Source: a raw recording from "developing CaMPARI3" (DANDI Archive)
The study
CaMPARI is a fluorescent calcium sensor that violet light converts permanently from green to red while calcium is high. It also dims reversibly on binding calcium, the opposite sign to GCaMP. The authors expressed CaMPARI1 and candidate variants in mice with viral vectors and compared them by two-photon imaging of visual cortex.

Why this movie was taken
It is one of many recordings made to compare variants. It shows variant 7, delivered by retro-orbital PHP.N-capsid virus, in living mouse phpV7-7, 110 µm deep by the recording's name, excited at 950 nm during visual stimulation (type and timing not stored). Left: fluorescence, fixed contrast. Right: the same area, with the fall below each pixel's 85th percentile in noise units, 1 (black) to 10 (white); dimming is white. Each frame averages 12 raw frames (30 Hz), so frames are 0.4 s apart; 150 frames, 0 to 59.6 s of the clip. It is a smoothed 172x172 px crop, enlarged 2-fold, of a 512x512 field; place and time were chosen using the authors' traces, so it is not a random sample. Scale not recorded. Motion and bleaching are uncorrected; noise mottle, movement, stray light or vessel shadows can also appear.

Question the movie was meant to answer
Does the sensor's fluorescence change during visual stimulation and, if so, where, when and how reversibly?

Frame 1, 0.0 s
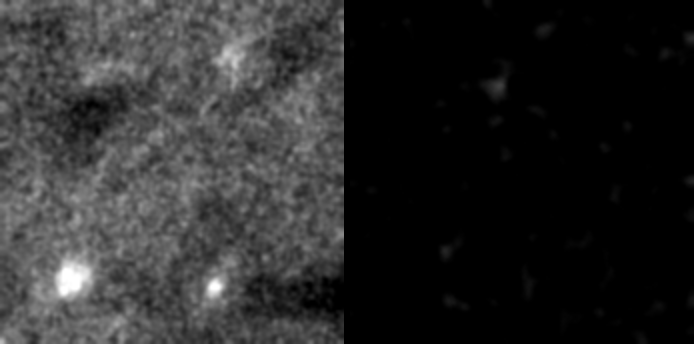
This is upper visual cortex in a living mouse, probably near the layer 1 to layer 2/3 border at 110 µm. Neurons here receive visual input on their dendrites. When they spike, voltage-gated calcium channels open, and cytosolic calcium rises within milliseconds, then falls over hundreds of milliseconds as pumps and exchangers clear it. CaMPARI variant 7 reports this in reverse: calcium binding to its calmodulin domain dims the green form, and unbinding restores it. The experiment asks whether visually driven calcium entry dims identifiable cells or the surrounding neuropil, and whether they recover. Lasting conversion needs violet light, so 950 nm imaging alone should mainly read the reversible dimming.

At the start the tissue looks close to its low-calcium state. The sensor gives a diffuse, grainy signal, probably from intermingled dendrites and axons, with a few compact brighter structures that could be somata, thick processes or sensor accumulations. Dark gaps, one of them elongated, are probably blood vessels or their shadows. The dimming map is almost black, and its faint patches, the clearest in neuropil away from the bright bodies, barely exceed noise. Neither widespread nor clearly cell-shaped calcium elevation is present yet, though each pixel's own bright level sets this baseline, so small or steady calcium would be missed.

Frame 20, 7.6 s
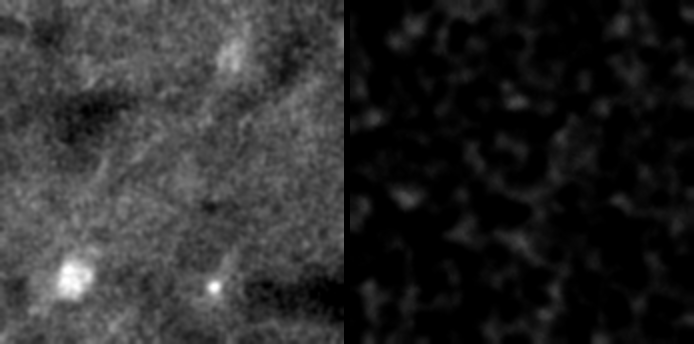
The neuropil dims weakly and together late in this interval, which a small calcium rise shared by many dendrites and axons could produce. From about 1 to 4 s the dimming map is essentially empty, so the sensor sits near its bright, calcium-poor level. Faint patches appear at about 5 s, then spread to 7.6 s across the tissue between the bright bodies, as mean neuropil fluorescence falls by nearly 4%. Calcium is not the only candidate: in mouse V1 even calcium-insensitive GFP dims when gratings appear, probably because dilating vessels absorb more light (PMC12119086), and a slow fall such as bleaching could add to it.

No cell-shaped dimming stands out. The large bright body loses only the 1 to 2% that its surroundings lose, and nothing beyond its own noise. It may be inactive, or too calcium-insensitive to show a small change. A slight focal shift could explain why a thin oblique process varies in clarity. The patches at 0 s vanished by 1.2 s, so they were probably noise.

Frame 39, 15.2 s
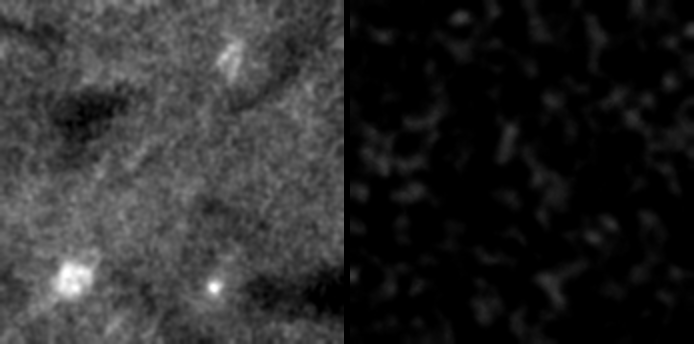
The faint tissue-wide dimming reverses and then returns, so bleaching cannot be its main cause. Neuropil fluorescence is lowest at about 8 s, recovers by 2 to 3% at 10.0 to 10.4 s, falls again by as much at 14.0 s and is brightening slightly by 15.2 s. The first recovery stays about 1.5% below the starting level, so a slow loss, perhaps bleaching, runs underneath. If the dips are calcium, many dendrites and axons had a small shared rise, cleared it within about 2 to 3 s, and began another; repeated visual drive or spontaneous shifts in cortical state could do this, but stimulus times are unknown.

The patches mostly do not recur at the same sites, so they are probably noise peaks on a small shared drop rather than particular active processes. Vessel dilation absorbing more light, or the focal shift that sharpens a thin dark curve below the upper bright structure at 15.2 s, remains a serious alternative. The large bright body still shows no clear dimming of its own.

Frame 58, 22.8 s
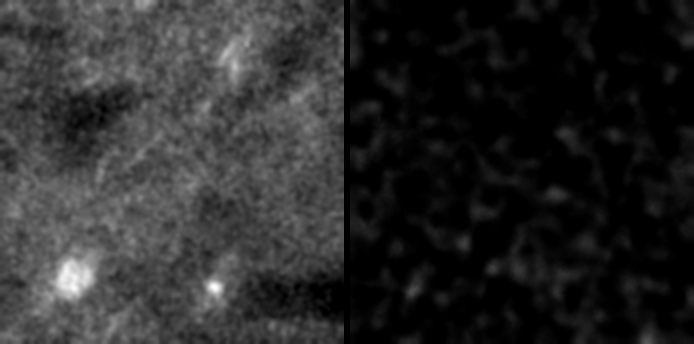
The large bright body now shows the first body-specific dimming that persists, so it may be a soma or thick process with a brief calcium rise. It loses 6 to 9% of its brightness above the surrounding tissue from about 16 s, twice what it varies by chance, then about 15% at 20.8 s, and half of that loss is gone by 22.8 s. If this is calcium, a burst of spikes could have opened voltage-gated channels, with clearance and sensor unbinding restoring the fluorescence over the next few seconds.

The evidence is modest but not easily explained by displacement: the body barely moves, and the loss follows its own brightness rather than its edges. A tissue-wide drop also peaks near 20.4 s, yet neuropil loses only about 2%, too little to account for the body. The smaller body dims by about 10% around 16 and 21 s, though it is smaller and noisier, so a focal change affecting both bodies remains possible.

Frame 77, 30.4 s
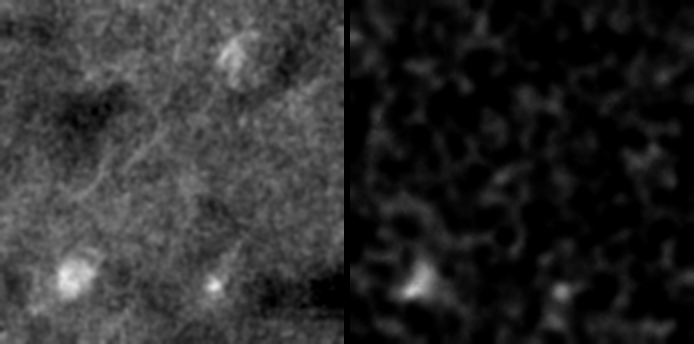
The large bright body dims in two further episodes, the second stronger than anything earlier, so a calcium rise in a soma or thick process is more plausible, though not established. From 25.2 to 27.2 s it keeps losing 12 to 15% of its brightness above the surrounding tissue while the neuropil is near its bright level, so a shared tissue drop cannot explain it. It half recovers at 28.0 s, then dims steadily to 16% at 29.2 s and 22% at 30.4 s. If calcium is responsible, spiking probably admitted it faster than pumps removed it, keeping more sensor in the dim, calcium-bound form.

Movement contributes at 29 to 30 s but does not account for the large body. Both bodies shift slightly together then, and much of the smaller body's 15 to 20% dimming fits that displacement. The large body's loss instead follows its brightness over most of its area. A focal shift remains possible, because the thin dark-edged curve below the upper structure sharpens as it did at 15.2 s. Recovery from this second episode has not yet been seen.

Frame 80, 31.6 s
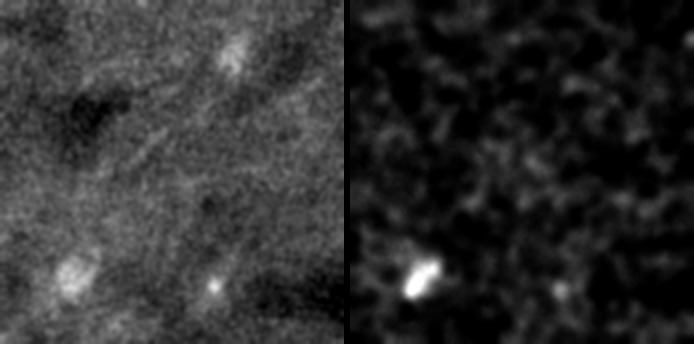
The large bright body, possibly a soma, probably undergoes a strong calcium rise of its own. Its loss of brightness above the surrounding tissue deepens from 22% at 30.4 s to about 34% by 31.6 s, near the top of the map's range, most steeply between 30.8 and 31.2 s. Counted from its start at about 28.4 s, the climb takes some 3 s. That would fit a train of spikes, each opening voltage-gated calcium channels before pumps have cleared the previous calcium, so more sensor accumulates in its dim, bound form; slow sensor binding could also contribute.

The response is strongest here but not exclusive: the smaller body holds a loss of 17 to 18%, about half as large. The upper structure does not dim and the neuropil falls by under 1%, which argues against a shared brightness drop. The large body stays in place, and its brightness falls in proportion from centre to edge without spreading. Sideways movement cannot do that, and simple defocus should broaden the body. A focal change is therefore less likely, though not excluded. Recovery would be a further test.

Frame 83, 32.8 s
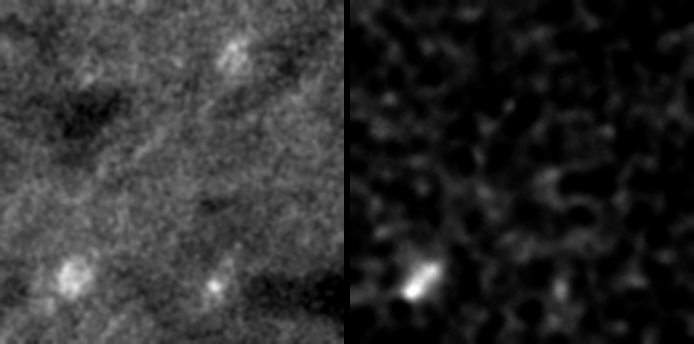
The large bright body, possibly a soma, holds near its peak, as expected if continuing calcium entry roughly balances removal or if the sensor keeps its calcium after entry slows. Its loss of brightness above the surrounding tissue is about 34% at 32.0 s and 30% at 32.8 s. That easing is only slightly larger than its chance variation, so recovery is not yet established. CaMPARI1 itself lets go of calcium slowly, at about 0.3 per second in vitro (PMC6202339); if variant 7 is similar, the plateau can outlast the spikes that caused it.

The smaller body stays dimmed too, by about 17%, while the upper structure shows none and the neuropil's faint signal is almost unchanged. The oblique process blurs and the small dark gap changes shape around 32.4 s, so focus did not hold perfectly. The large body nevertheless keeps its place and its profile, so movement is unlikely to set its depth of dimming. Return to baseline is not yet seen.

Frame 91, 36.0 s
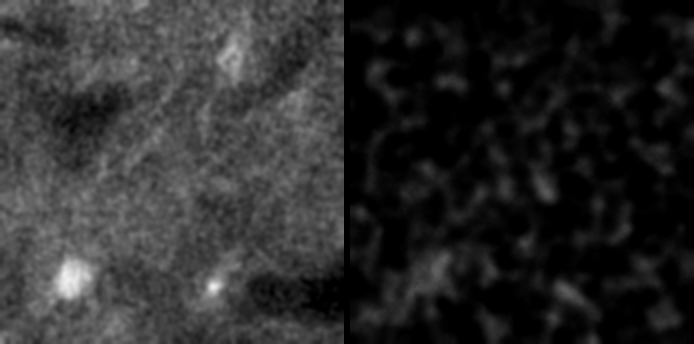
The large bright body, possibly a soma, now recovers a little over half of its fluorescence as the sensor releases calcium. It is still 31% down at 33.2 s, then 24% at 34.0 s, about 20% at 34.4 to 35.2 s and 13% at 36.0 s, when the body again looks bright and compact. Pumps and exchangers usually lower cytosolic calcium faster than this once spiking stops, so sensor unbinding may set the pace: purified CaMPARI1 releases calcium with a time constant of about 3.4 s (PMC6202339), though variant 7's own rate is not known here. A few continuing spikes could also prolong it.

This reversal rules out bleaching or lasting conversion as the main cause. The loss shrinks over the whole body rather than jumping from one edge to the other, which favours calcium over sideways movement. Focus still drifts, as the oblique process sharpens. The smaller body remains 11 to 17% dimmed and has not recovered in step, so the two bodies' signals have partly different sources. The neuropil changes by less than 1%.

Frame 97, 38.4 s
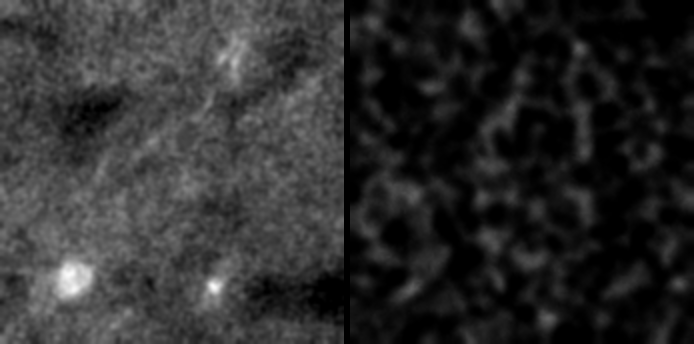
The large bright body, possibly a soma, pauses in its recovery and then regains more fluorescence, probably as calcium falls and the sensor unbinds it. It stays 14 to 16% below baseline from 36.4 to 37.6 s, with a weak, compact patch over the whole body. It is then 9% down by 38.4 s, leaving a faint oblique streak, so recovery is well advanced but incomplete. A few late spikes or slow unbinding could explain the pause. The streak's position at the edge also fits slight movement.

The smaller body brightens from 16% down at 36.4 s almost to baseline by 38.0 s, ending its long dim period. The neuropil does the reverse: its faint, widespread dimming returns by 38.0 to 38.4 s, a fall of about 1%. These opposite trends suggest that body and neuropil signals have partly separate sources. The neuropil change remains near noise, and focus still shifts: the oblique process sharpens and appears to reach the upper structure around 37.6 to 38.0 s, where no clear calcium event appears.

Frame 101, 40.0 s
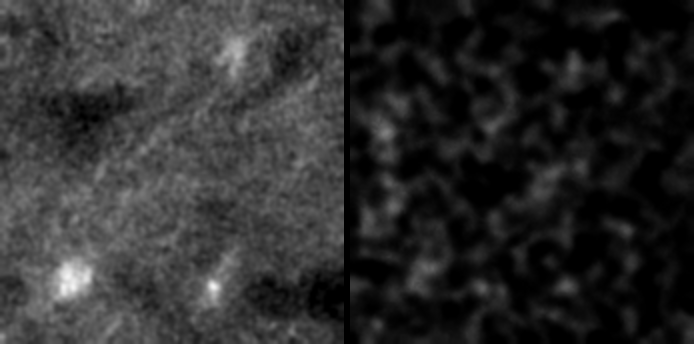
The large bright body, possibly a soma, stops recovering and dims slightly again, though with nothing like the strength of its main event. Its loss is about 8% of its brightness above the surrounding tissue at 38.8 s and 14% at 40.0 s. The smaller body falls more abruptly, from near 8 to 18% down at 39.6 s, and a neuropil patch beside the small dark gap dims too. With the neuropil also low, all these changes coincide, so a shared brightness or focal change explains them better than new spiking in one cell; a few spikes in the large body cannot be excluded.

Focus does shift around 39.2 s: a short process attached to the smaller body becomes clearer, the oblique process changes form, and the large dark gap, probably a vessel, broadens. Yet this produces nothing like the strong dimming of about 31 to 33 s, which modestly favours calcium for that event, although the direction and size of the two movements may differ. The neuropil keeps a faint, patchy dimming, slightly stronger beside the large gap, where a moving vessel shadow could explain it.

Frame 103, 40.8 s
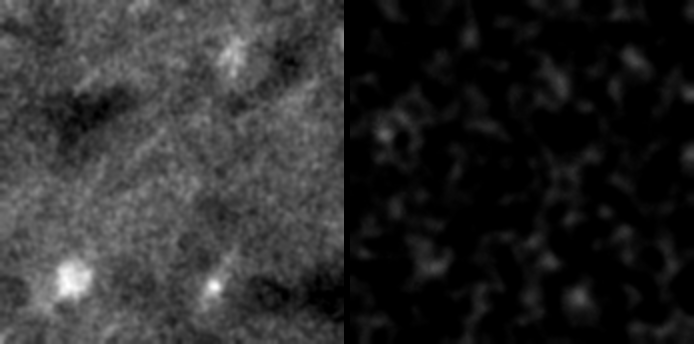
The neuropil's faint dimming fades almost everywhere within 0.8 s, ending the shared drop that returned at about 38 s. Its mean fluorescence rises by about 1%. If this is calcium, many dendrites and axons cleared a small rise together over roughly 3 s, much as they seemed to do earlier. A fading this uniform, with no process standing out, fits a small brightness, blood-volume or focus fluctuation equally well.

The two bright bodies brighten at the same time. The smaller body goes from about 15% down to baseline, and the large body, possibly a soma, from 14 to 8% down, its weak patch shrinking to a curved remnant along one edge. This joint recovery supports a shared cause for their dip near 40 s, over new spiking in either. A faint spot appears by 40.8 s beside the smaller body, but it sits off the body's bright centre and is too brief to call a response. The patch beside the large dark gap, probably a vessel, outlasts most of the neuropil signal, so a local vessel or shadow shift remains its likelier source.

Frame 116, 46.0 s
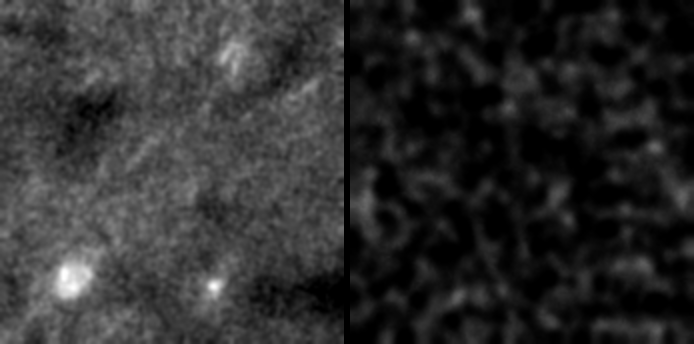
The neuropil spends most of this interval near its calcium-poor state, then dims faintly and broadly at the end. The map is nearly empty from 41.6 to 44.4 s, gains scattered weak patches by 45.2 s and fills across the tissue by 46.0 s, as the fluorescence itself darkens slightly. A small calcium rise shared by many dendrites and axons could do this, and similar rises several seconds apart would fit repeated visual drive or shifts in cortical state. However, some patches now form parallel bands across unrelated tissue, which neural processes would not produce; they probably follow the scan lines and point to a brightness fluctuation or movement. The shared drop is therefore weaker evidence for neuropil calcium than before.

The large bright body, possibly a soma, stays bright and is not singled out even at 46.0 s, so this shared drop alone does not reproduce its strong event at 31 to 33 s. The faint spot beside the smaller body is gone by 42.4 s.

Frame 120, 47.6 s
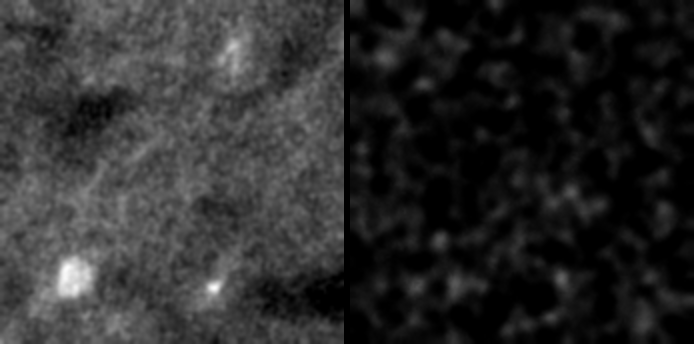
The neuropil's faint shared dimming partly clears, holding through about 46.8 s and then thinning to scattered weak patches by 47.6 s, when nearly half of the 2% fluorescence loss has been regained. If it reports calcium, many dendrites and axons were removing a small rise within a second or two. The parallel bands fade along with it, however, so a passing brightness fluctuation or movement explains the episode at least as well.

The large bright body, possibly a soma, shows no lasting calcium event. A weak patch on its lower edge at 46.8 s marks a loss of about 10%, which shrinks to 4% by 47.6 s, while the body shifts slightly and then returns. That fits displacement better than spiking. The smaller body stays about 10% dimmed throughout. A small spot also persists from 46.8 to 47.6 s at the rim of the small dark gap, probably a vessel, where a moving edge would darken adjacent tissue. The smaller body's short process lengthens and the oblique process resolves into a thin line, indicating a focal shift, yet neither dims in a process-shaped pattern.

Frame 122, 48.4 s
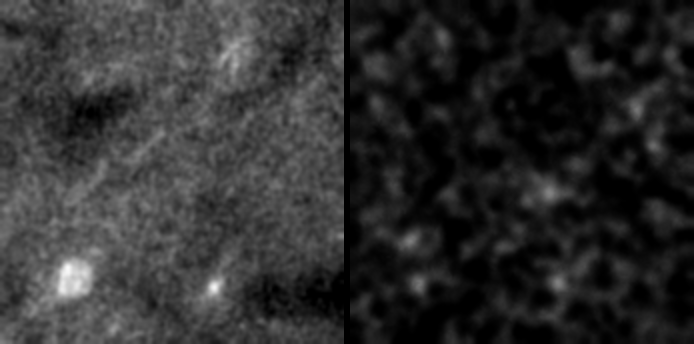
The two bright bodies and part of the neuropil dim slightly by 48.4 s, but nothing here matches the strong calcium event of 31 to 33 s. The smaller body, possibly a thick process, keeps a weak patch over it at 47.6, 48.0 and 48.4 s. The large body, possibly a soma, holds another toward one side, and both strengthen a little in the last frame. A few spikes could admit this much calcium, but both bodies stay bright, and faint dimming returns across the neuropil at the same time, so a shared brightness drop is as likely.

The most sustained local change is in neuropil at the small dark gap, where dimming gathers into one patch over 0.8 s. Local dendrites or axons could be active, but the gap's outline blurs while the oblique process sharpens and the upper structure looks forked, so focus is probably shifting and a moving vessel shadow is the likelier cause. A further spot beyond the large body's edge lies in neuropil and is compact only at 48.4 s.

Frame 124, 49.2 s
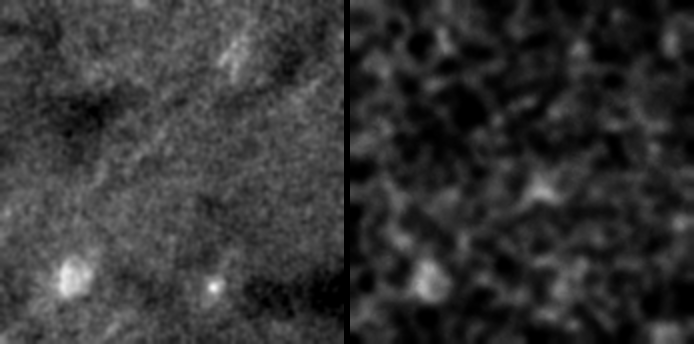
Dimming becomes general across this tissue, and the large bright body, possibly a soma, may begin another calcium rise within it. The neuropil reaches its darkest level so far, about 3% below that of 44 s, with the steepest fall between 48.0 and 48.8 s. The smaller body and the upper structure are each about 15% down, the upper structure for the first time. The large body loses most, going from 11% at 48.4 s to 21% at 49.2 s as its patch grows from a small spot to a compact shape covering most of the body. Renewed spiking could admit calcium faster than pumps remove it.

Because everything bright dims together, a brightness, focus or blood-volume change explains much of this onset, and only the large body's excess is a candidate for its own calcium. Sideways displacement is unlikely, since the loss follows the body's brightness. The patch beside the small dark gap persists and strengthens slightly, compatible with a vessel shadow or local activity.

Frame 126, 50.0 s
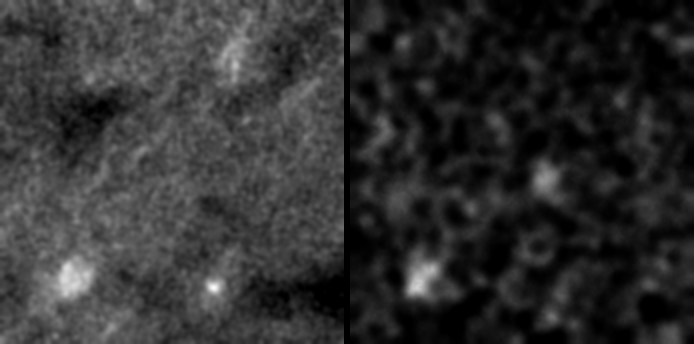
The large bright body, possibly a soma, probably undergoes a calcium rise of its own, with spiking admitting calcium faster than pumps remove it. Its loss reaches 25% of its brightness above the surrounding tissue at 50.0 s, while the neuropil brightens and the upper structure regains most of its fluorescence. A general brightness drop therefore no longer explains the growth. The loss stays below the 34% of 31 to 33 s. On the map it narrows into an oblique streak, but in fluorescence the loss scales with the body's brightness and the body does not move appreciably. I would therefore read the streak as neither displacement nor uneven calcium. A focal contribution remains possible.

The neuropil patch near the small dark gap also outlasts the shared drop, becoming rounder and sitting slightly away from the gap. It is now the strongest local dimming in the neuropil, so activity in a dim cell or dendrite cluster is plausible, though the gap darkens a little too, as a vessel shadow would. A faint ring in nearby neuropil from 49.6 s could be smoothed noise. The smaller body peaks at 49.6 s and is already brightening by 50.0 s.

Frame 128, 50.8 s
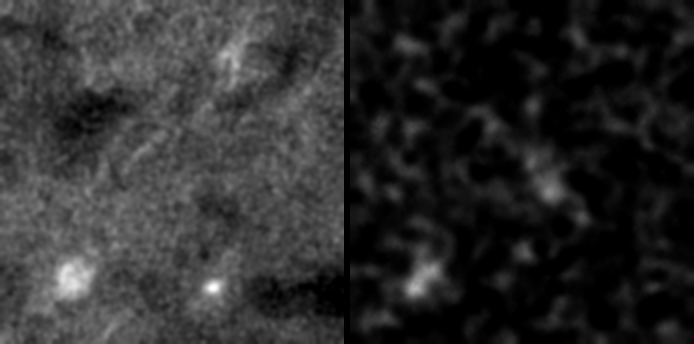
The large bright body, possibly a soma, stops gaining calcium and holds close to the top of its smaller rise. Its loss is about 24% at 50.4 s and 21% at 50.8 s, a change no larger than its chance variation. Slower spiking would let pumps and exchangers catch up, with sensor unbinding delaying the visible recovery. The surrounding neuropil brightens by 1% over the same 0.8 s, and the smaller body goes from about 14 to 6% down, so the shared dimming that accompanied the onset has largely ended. What remains in the large body outlasts it, which favours a signal of its own.

The neuropil patch near the small dark gap is also still there, almost as strong as at 50.0 s. It stretches and shifts toward the gap, so a moving vessel shadow remains possible alongside a calcium rise in local dendrites or a dim cell. The faint ring breaks into a spot by 50.8 s, so it was probably noise rather than a soma.

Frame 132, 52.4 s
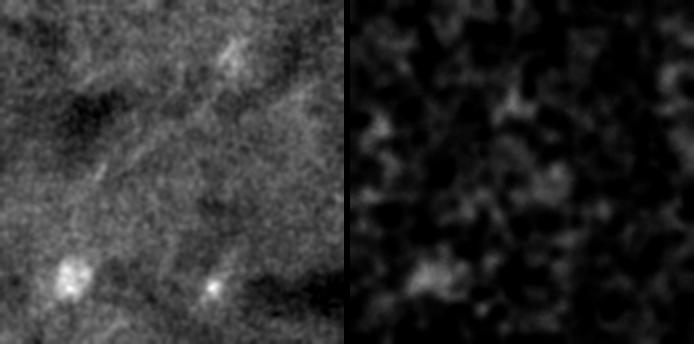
The large bright body, possibly a soma, probably holds its smaller calcium rise for about another second before clearing some of it. It stays 20 to 22% dimmed from 51.2 to 52.0 s, then becomes 16% dimmed and more diffuse on the map by 52.4 s. A few continuing spikes could have balanced removal by pumps and exchangers; slow sensor unbinding could equally prolong the signal. The smaller body stays within about 6% of its bright level, so the two no longer move together.

At 51.6 s a faint line of dimming extends from the body on both sides, with a trace left on one side at 52.0 s. Calcium in attached processes could do this, but it is near noise and gone by 52.4 s. Focus is also shifting: the oblique process seems to reach the upper structure, so movement may contribute.

The neuropil patch near the small dark gap weakens and spreads but remains about 3% darker than it was before 48 s. Its persistence over some 4 s makes random noise unlikely. A dim, out-of-focus cell, local dendrites or a vessel shadow could each account for it.

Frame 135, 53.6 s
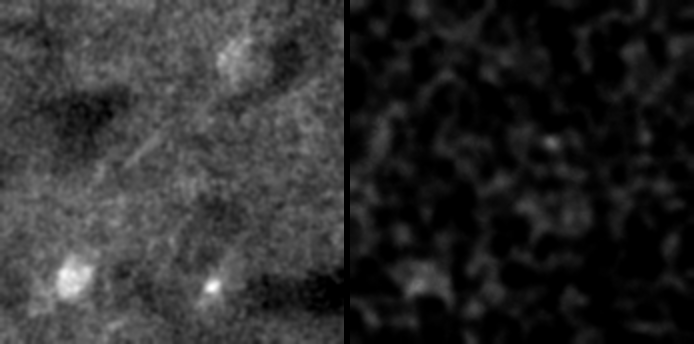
The large bright body, possibly a soma, keeps part of its smaller calcium signal, or at least its sensor does, and shows no clear further recovery. Its loss stays at 13 to 16% of its brightness above the surrounding tissue from 52.4 to 53.6 s, although its patch on the map looks fainter and becomes an arch. A few late spikes or slow sensor unbinding could hold it there; so could a small focal shift, since the oblique process sharpens, the upper structure rounds and the large dark gap broadens. The body is not yet at baseline.

The clear change is in the neuropil patch near the small dark gap, which recovers fully by 53.6 s, about 5 s after it became distinct, and does so while the neuropil around it hardly changes. Its rise and fall at one place would fit a slow calcium signal in a dim cell or dendrite cluster; a vessel shadow passing over the tissue would look similar. One tiny spot elsewhere in neuropil strengthens from 52.8 s, but it is much smaller than a soma and movement or noise is as likely.

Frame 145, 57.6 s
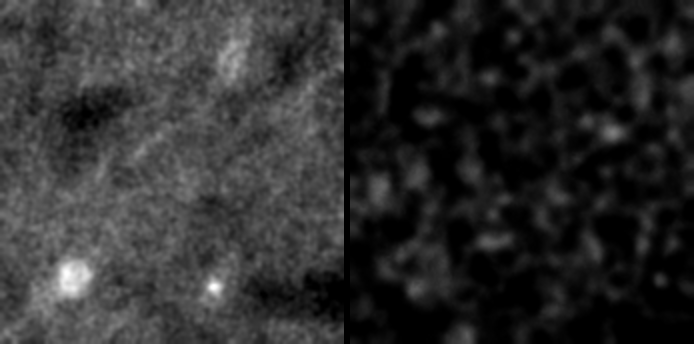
The large bright body, possibly a soma, completes its second large recovery, as expected once pumps and exchangers have lowered calcium and the sensor has unbound it. Its loss falls from about 16% at 53.6 s to 12% at 54.4 s and 3% at 55.2 s, and is absent from 55.6 to 56.4 s, while the body is bright and compact. This rise was therefore reversible like the first, though weaker, and bleaching cannot explain it. The oblique process blurs around 55.6 s and then resolves into fine parallel lines by 56.8 s, so not every focal shift mimics a response, although one of a different direction or size still could.

The neuropil is near its calcium-poor state by 56.4 s, then dims faintly and broadly by 57.6 s, losing about 1.4%. The body loses about 10% in the same second, under a weak, ring-like patch, and the smaller body dims slightly. A shared brightness drop or small neuropil calcium rise fits this better than strong new spiking, though the large body again loses most. The tiny neuropil spot is gone by 54.4 s and was probably noise.

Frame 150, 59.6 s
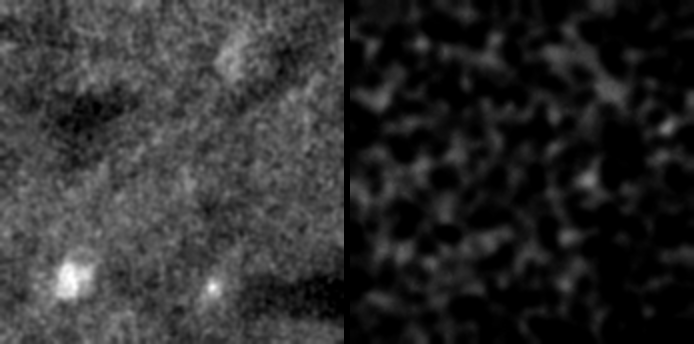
The large bright body, possibly a soma, ends the clip near its calcium-poor state: its loss of about 10% at 57.6 s halves over the next second, so that was not the start of another strong calcium event. The smaller body dims at the very end, but over only two frames, where smoothing at the clip's edge leaves more noise. The neuropil keeps a faint, shifting mottle. Its clearest patch, just below the upper structure, gathers from about 58.8 s where a dark oblique band, probably a vessel edge, lengthens, so a moving shadow explains it better than active dendrites.

Overall, the sensor shows one strong, reversible dimming of the large body, peaking at 31 to 33 s and recovering over several seconds, and a weaker one from about 49 s to 54 s, with smaller dips near 20 and 26 s. These probably report calcium, and sideways movement does not explain them, though a focal contribution is not excluded. The smaller body dims about half as much and less consistently. The neuropil's shared dips and the patch near the small dark gap remain ambiguous. Without stimulus times, none of these can be called visually driven.

